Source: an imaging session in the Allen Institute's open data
# New pictures in visual cortex: a change signal that weakens at rest, and responses that fade within the hour

A mouse runs fast on a disc and watches eight photographs it has never seen, licking for water whenever one replaces another. In the upper layers of its primary visual cortex, a changed picture recruits three times as many excitatory cells as a repeated one. Late in the hour the mouse rests for a few minutes. The cortex goes on answering the pictures, but partly with other cells, and a change barely stands out. Changes now recruit half as many cells, while eye movements make repeated pictures look fresh.

The cells that stand for a picture also shift while the mouse runs steadily. One of the most active loses 95% of its response in about half an hour, and others fade with it. Through this the mouse's performance holds level. Most of its misses involve one particular picture, which these cells register perfectly well.

## The circuit and the experiment

Excitatory cells in layer 2/3 of primary visual cortex combine input from layer 4 and from their neighbours, and send the result to higher visual areas. Local inhibitory cells, themselves sensitive to movement and arousal, regulate how much gets through.

This Allen Institute session followed 122 excitatory cells, 175 µm deep, in one head-fixed adult female mouse. The cells made the calcium indicator GCaMP6f and were imaged 31 times a second. Here a cell is called "active" when it produced a detectable calcium event. That favours bursts, so all counts underestimate firing. The neuropil, the mesh of axons and dendrites between the cells, gave a second, pooled measure of local activity.

Pictures flashed for 250 ms, separated by 500 ms of grey. Each repeated an unpredictable number of times before changing, and a premature lick postponed the change. Occasionally a flash was skipped. The mouse had learned the task on other pictures, and this was its first day with these, which I number 1 to 8. Grey screen preceded and followed the hour-long task, and a short film closed the session. All measurements come from this one mouse. Other work is cited by name, and the mechanisms are interpretations.

## 1. A few cells mark each picture's arrival, and others its departure

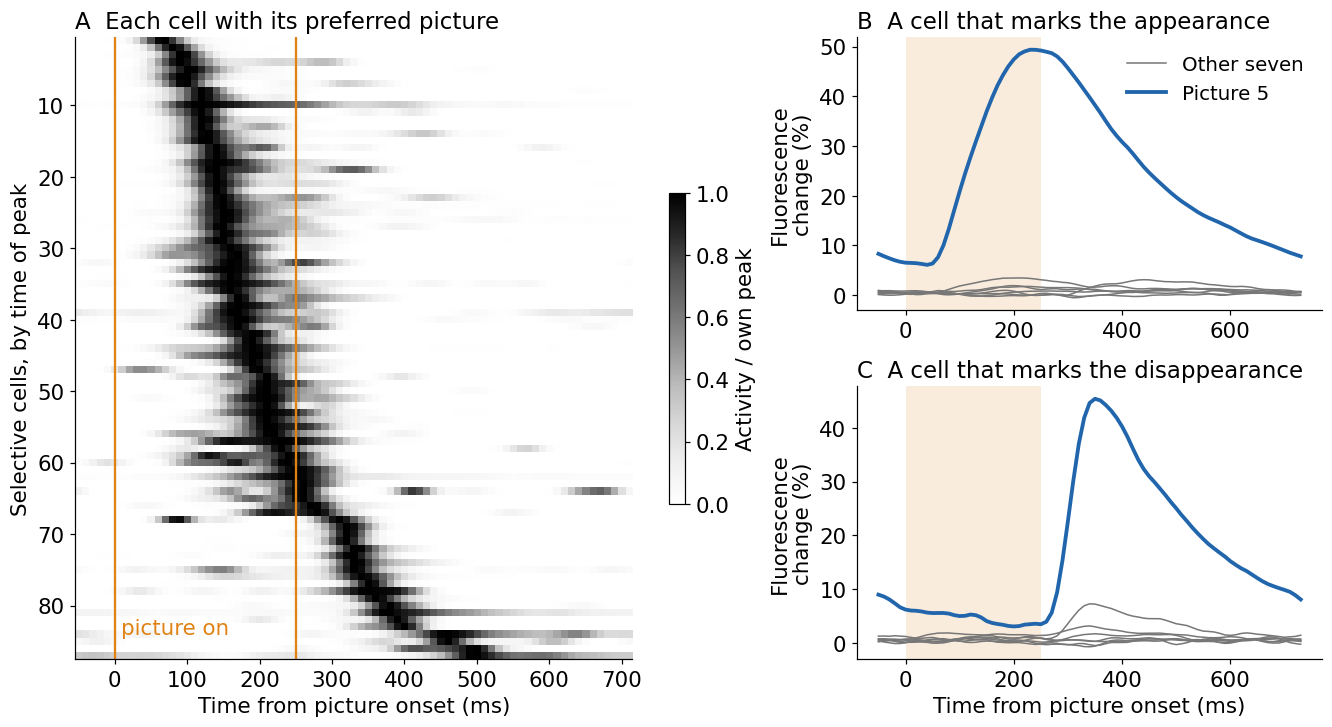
*A: average activity of the selective cells around their preferred picture; orange lines mark its start and end. B, C: two cells that prefer the same picture.*

Of the 122 cells, 87 distinguished among the pictures, and the second-best picture typically drew only 30% of the response to the best. Activity was sparse and unequal. An average flash activated about three cells within half a second. The typical selective cell answered just 8% of the flashes of its favourite, and six cells supplied half of all the activity. Even so, the population's fluorescence identified the picture on 75% of held-out flashes, where chance is 12.5%.

Sixty-seven selective cells peaked during the picture, typically 160 ms after its onset. Sixteen peaked 40 to 170 ms after it vanished, and four later still. I call the sixteen offset cells, although with flashes of one length a slow response to onset cannot be excluded. They were about as selective as the onset cells. The period after offset held 38% of the flash-related activity, and 59% for picture 5. A return to grey reverses the contrast step at every point in the picture, so it probably drives its own set of receptive fields.

Among the cells that lit up enough to be found at all, the quiet ones were often just waiting for another stimulus. The film reliably drove 22 of the 35 cells that had no clear picture preference, and a cell's activity in the task said little about its activity in the film (rank correlation 0.05).

## 2. The change signal survives a missed response but weakens at rest

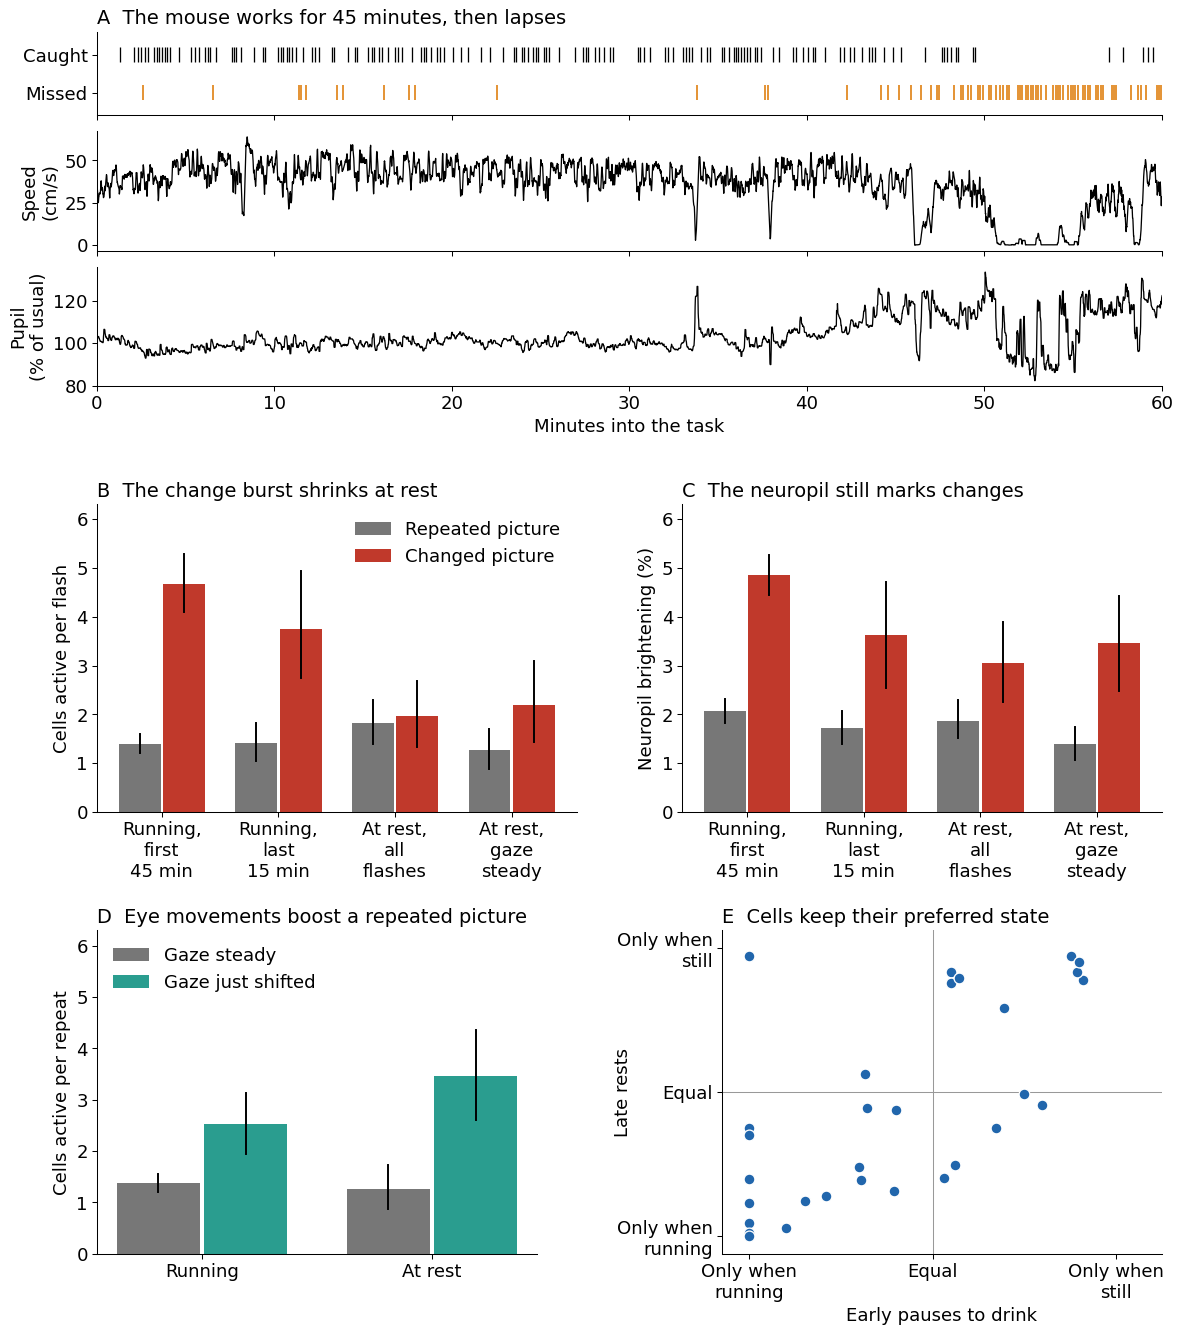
*A: outcome of each change, running speed and pupil diameter. B: cells active in the first 220 ms of a flash. C: the neuropil's response to the same flashes. D: repeats with and without a shift of gaze since the previous flash. Lines on bars are 95% intervals. E: each dot is one cell's preference for running or stillness, measured in two separate periods.*

For 45 minutes the mouse ran about nine-tenths of the time and caught 134 of 151 changes. In this state a changed picture activated 4.7 cells within 220 ms, before the lick, and a repeated picture activated 1.5. The ratio was 3.2 (95% interval 2.9 to 3.5), or 1.7 in the cells' summed fluorescence. This is the standard result, usually explained by adaptation: repetition weakens the inputs that one picture uses, and the next picture arrives over fresh ones (Hu and colleagues, 2021, PLoS Computational Biology).

In the last quarter hour the mouse alternated between running and resting. While it ran, the 32 changes still activated 3.7 cells against 1.4 for repeats. Even the 17 that it ignored activated 3.4. The burst therefore needs neither a lick nor a reward.

At rest, 33 changes activated only 2.0 cells and repeats activated 1.8, a ratio of 1.1 (0.7 to 1.5). The cells' summed fluorescence showed the same loss, its ratio falling from 1.7 during late running to 0.7 at rest. Yet the surrounding tissue still registered the change. The neuropil answered changes 1.6 times as strongly as repeats (1.1 to 2.2), compared with 2.1 times during late running.

The eyes account for part of the lost contrast. Gaze shifted before 19% of resting repeats, against 12% in late running and 1% during steady work. After a shift, a resting repeat activated 3.5 cells instead of 1.3, and shifts boosted repeats during running too (panel D). An eye movement probably carries the old picture onto unadapted inputs. With gaze steady, 25 resting changes activated 2.2 cells against 1.3 for repeats, a ratio of 1.7 (1.2 to 2.5). The neuropil's ratio was then 2.5, as large as during running, although the cells' summed fluorescence still showed no clear difference.

Adaptation thus appears to operate in the resting animal too. What shrinks is the number of cells that a change brings to burst, and my guess is that the running state supplies the amplification that turns fresh input into bursts. The mouse also caught no changes at rest, and its eye was about a quarter less open, so stillness cannot be separated from withdrawal from the task.

## 3. Stopping hands the picture to different cells

Thirty cells were active enough in the last 20 minutes to compare the two states. Twelve responded to their preferred picture at least three times more strongly during running. Eight responded at least three times more strongly at rest.

These preferences were already present much earlier. During the first 40 minutes the mouse halted for a few seconds to drink each reward, with its average gaze almost unchanged. Seventeen of those 20 cells leaned the same way in the drinking pauses as in the late rests, and across all 30 the two measures correlated at 0.65 (panel E above). An animal collecting water and an animal ignoring the task thus favour similar cells. This points to locomotion as the common factor, although a small shift of the tissue on stopping could contribute.

State also shaped which cells acted together. In the first 40 minutes, cells sharing both a picture and a state preference fluctuated together from flash to flash (correlation 0.15, 16 pairs). Cells sharing a picture but preferring opposite states were weakly opposed (−0.08, 21 pairs). During steady running, with slow changes and behaviour accounted for, almost nothing was shared: 0.014 for cells preferring the same picture and 0.010 for other pairs. Cells preferring the same picture were not clustered in space. The groups here look like nearly independent cells that a common stimulus and a common state recruit together, though such sparse bursts would hide weak coupling.

Locomotion is known to have mixed effects on these cells. Dipoppa and colleagues (2018, Neuron) found that it raised visual responses in 17% of pyramidal cells and lowered them in 3%, and that it also raised the responses of the main inhibitory classes. If running increases both excitation and inhibition, each cell's balance of the two could decide which state it favours.

## 4. Some cells drop out as the pictures become familiar

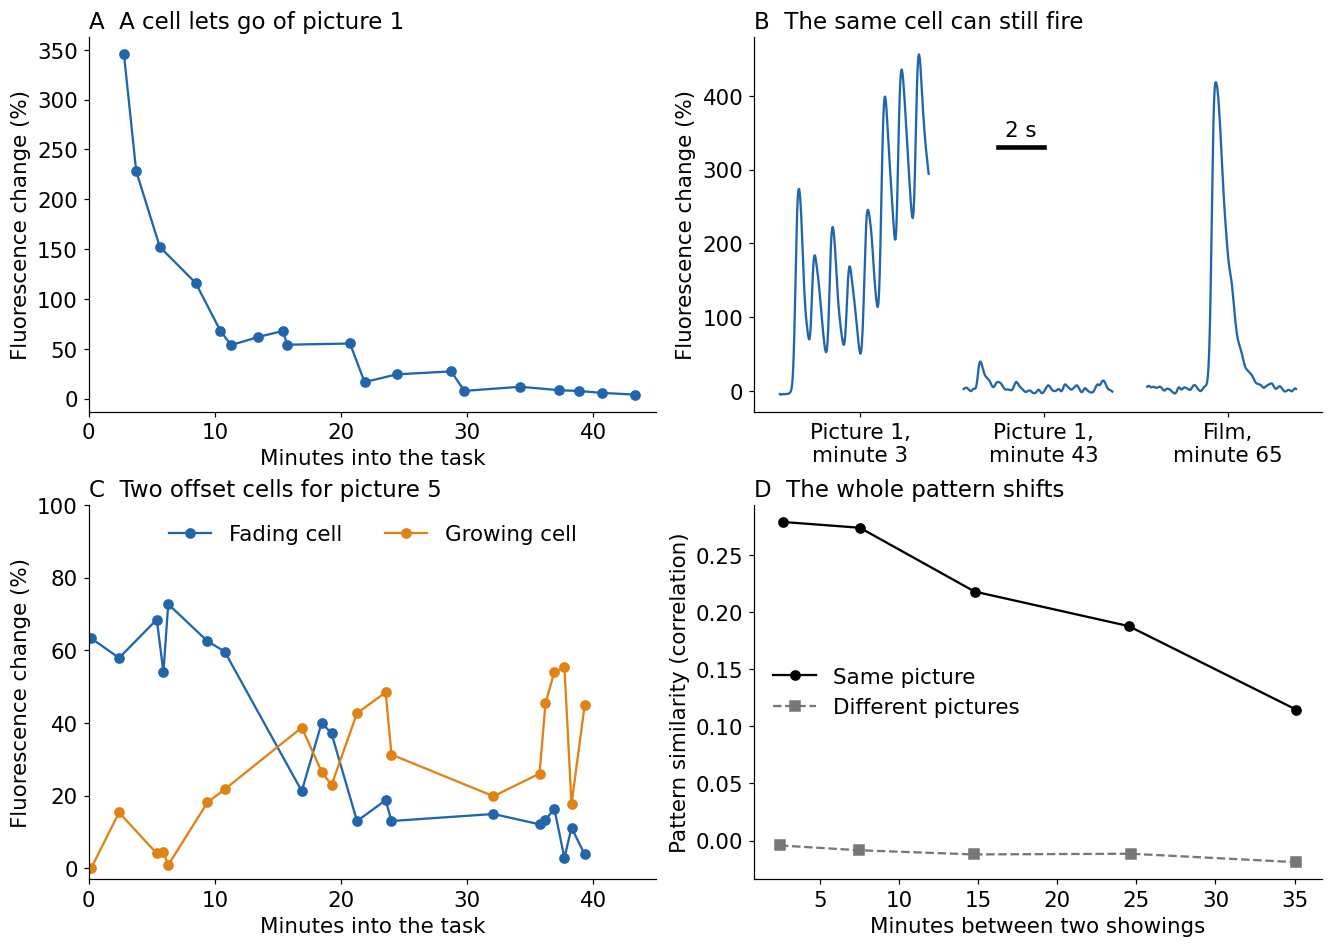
*A, C: responses during running, one point for each series of repeats. B: the cell in A early, late, and at its largest response to the film. D: similarity of the population's response on two occasions, with every cell weighted equally.*

During the 45 minutes of steady work, and counting only flashes seen while running, 26 of the 87 selective cells changed progressively. Sixteen faded and ten grew. Shuffling the order of the showings gave four such cells on average and never more than 13.

The clearest fading cell brightened by 130% to picture 1 in the first quarter hour and by 7% in the third. Two offset cells for picture 5 crossed over, one falling from 62% to 12% while the other rose from 6% to 35%. Across the population, two showings of a picture correlated at 0.28 when less than five minutes apart, and at 0.12 when more than half an hour apart.

The balance was downward. Between the first and third quarter hours, the neuropil's response to repeats fell by 35% and the cells' summed activity by 13%. Yet much of the code carried over. A readout fitted to the first quarter hour still named 63% of flashes in the third, against 73% for an up-to-date one. The mouse caught 86% of changes in the first period and 88% in the third.

Behaviour can masquerade as this kind of drift (Sadeh and Clopath, 2022, eLife), and it may explain part of it here. Fourteen of the 26 trends survived allowance for speed, pupil and gaze. The imaged tissue also drifted. Nearly all the growing cells gained baseline brightness relative to their surroundings, typically by 4%. Their growth, and some of the shift in the whole pattern, may therefore reflect cells moving into focus.

Lost focus is an unlikely account of most of the fading. The typical fading cell kept its baseline brightness, and 12 of the 16 reached at least half their early peak during the film. The cell that abandoned picture 1 did dim by a tenth up to minute 30, but its baseline then largely recovered while its response to the picture stayed near 5%. It went on to brighten by about 400% during the film, close to its early peak.

Familiar pictures are known to evoke less activity in this layer than new ones (Garrett and colleagues, 2020, eLife). This session suggests that the reduction starts within minutes and falls heavily on particular cells. Their inputs may weaken, or inhibition aimed at them may strengthen. With no familiar pictures shown for comparison, novelty remains a likely cause and an unproven one.

## 5. The mouse misses a picture that these cells report clearly

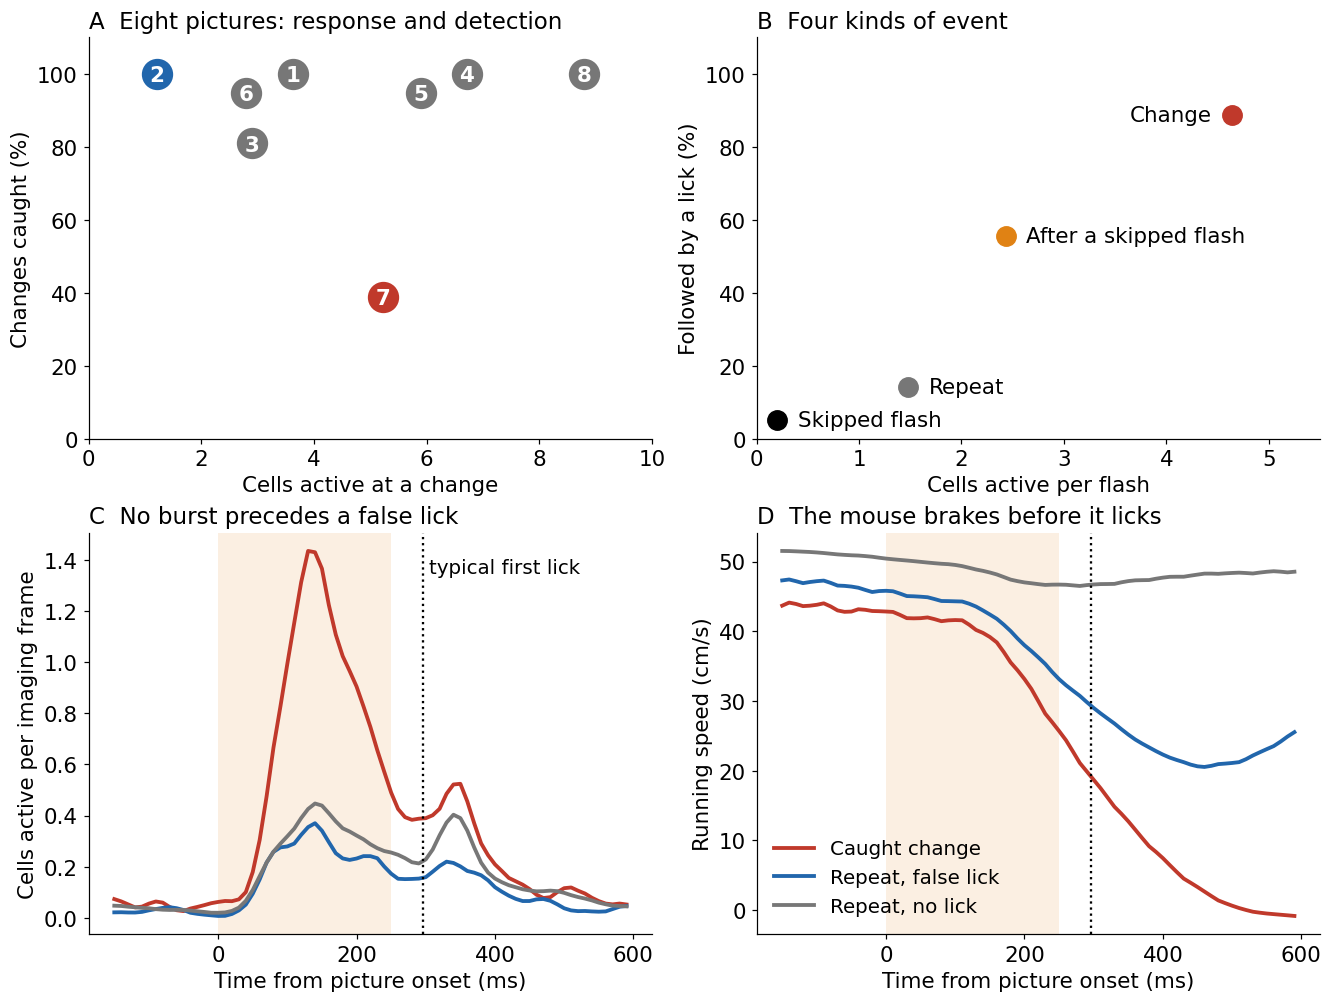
*First 45 minutes. A: numbers identify pictures. B: average recruitment and licking for four kinds of event. C, D: cell activity and running speed, in the same colours; shading marks the picture.*

While working, the mouse caught 127 of 133 changes to seven of the pictures, but only 7 of 18 changes to picture 7. The trouble ran in one direction, for it caught 17 of 18 changes away from that picture.

The recorded cells had no such difficulty. Missed changes to picture 7 activated 4.9 cells, about as many as caught ones (5.7) and far more than its repeats (1.3). The population identified the picture on 9 of the 11 misses. Picture 2 was the opposite case. Its arrival activated only 1.2 cells, four times as many as its own repeats but fewer than an average repeat, and the mouse caught it 19 times out of 19.

The decision therefore cannot be a simple threshold on activity in this patch. Asymmetries between pictures are known in this task (Hu and colleagues, 2021). The likeliest explanation here is that the patch views only a small part of the screen, while the mouse relies on other parts or on a much wider pool of cells. Picture 7 may be rich in features here and poor where it counts.

## 6. Recruitment tracks the odds of a lick but does not foretell each one

Across kinds of event, cortex and behaviour agreed well (panel B). A skipped flash activated 0.2 cells and drew a lick 5% of the time. An ordinary repeat activated 1.5 cells and drew a lick 14% of the time. The unchanged picture returning after a skipped flash activated 2.4 cells and fooled the mouse on 56% of 72 occasions. A real change activated about 4.6 and drew a lick 89% of the time. Only one cell clearly increased its activity during the gap itself. This ordering fits adaptation: a longer pause lets inputs recover, so the old picture looks partly new.

The action began quickly. Picture identity was readable from the cells by 100 ms, and the change burst peaked near 140 ms. The mouse started braking at about 150 ms, and its tongue reached the spout at a median of 296 ms. The decision is thus under way before many onset cells have peaked, and the offset cells come too late to start it.

False alarms were far more common than misses. They came with shallower braking, to about half speed, and with no burst. Before 225 false licks, a repeated picture activated 1.2 cells, against 1.5 when the mouse held back. After skipped flashes, too, recruitment was much the same with and without a lick. The neuropil did show a small excess on false alarms, but only once braking had begun. The clearer effect followed the action: activity after picture offset fell from 1.0 cell to 0.6. The impulse behind these errors probably arises elsewhere, and this patch then registers the interruption of running, or the brain movement that accompanies it.

## 7. The pupil widens as the mouse gives up

The mouse's withdrawal did not begin with drowsiness. Through the working period its pupil mostly stayed between 97% and 107% of its usual diameter. It began a sustained widening around minute 39, some five minutes before performance broke down.

During late running the pupil was 17% wider than usual, although the mouse ran more slowly, at 42 against 49 cm/s. It then caught only 15 of 32 changes. At rest the pupil swung between about 88% and 117%, and the mouse caught none of 33.

Mice are known to disengage at both low and high pupil-linked arousal (Hulsey and colleagues, 2024, Cell Reports). This one had drunk nearly a millilitre by minute 45, so satiety may have both ended its interest and altered its arousal. Pupil and elapsed time cannot be separated here. The two kinds of lapse did differ in the cortex, however. During wide-pupilled running the cells kept strongly signalling changes that the animal often left unanswered. At rest a change still reached this patch but recruited about half as many cells.

## What the session adds up to

This patch of layer 2/3 reports which picture has appeared or vanished, and responds most when the picture is fresh, whether through a change, a pause or a movement of the eyes. Which cells carry the report depends on whether the animal is running and on how long it has been seeing the picture. The emphasis on change persisted in the neuropil in both states, as adaptation predicts, but it recruited more cells during running. That result rests on 33 changes in a few minutes of rest. A mouse that performs the task while sitting still would show whether the larger burst needs the running or the engagement.

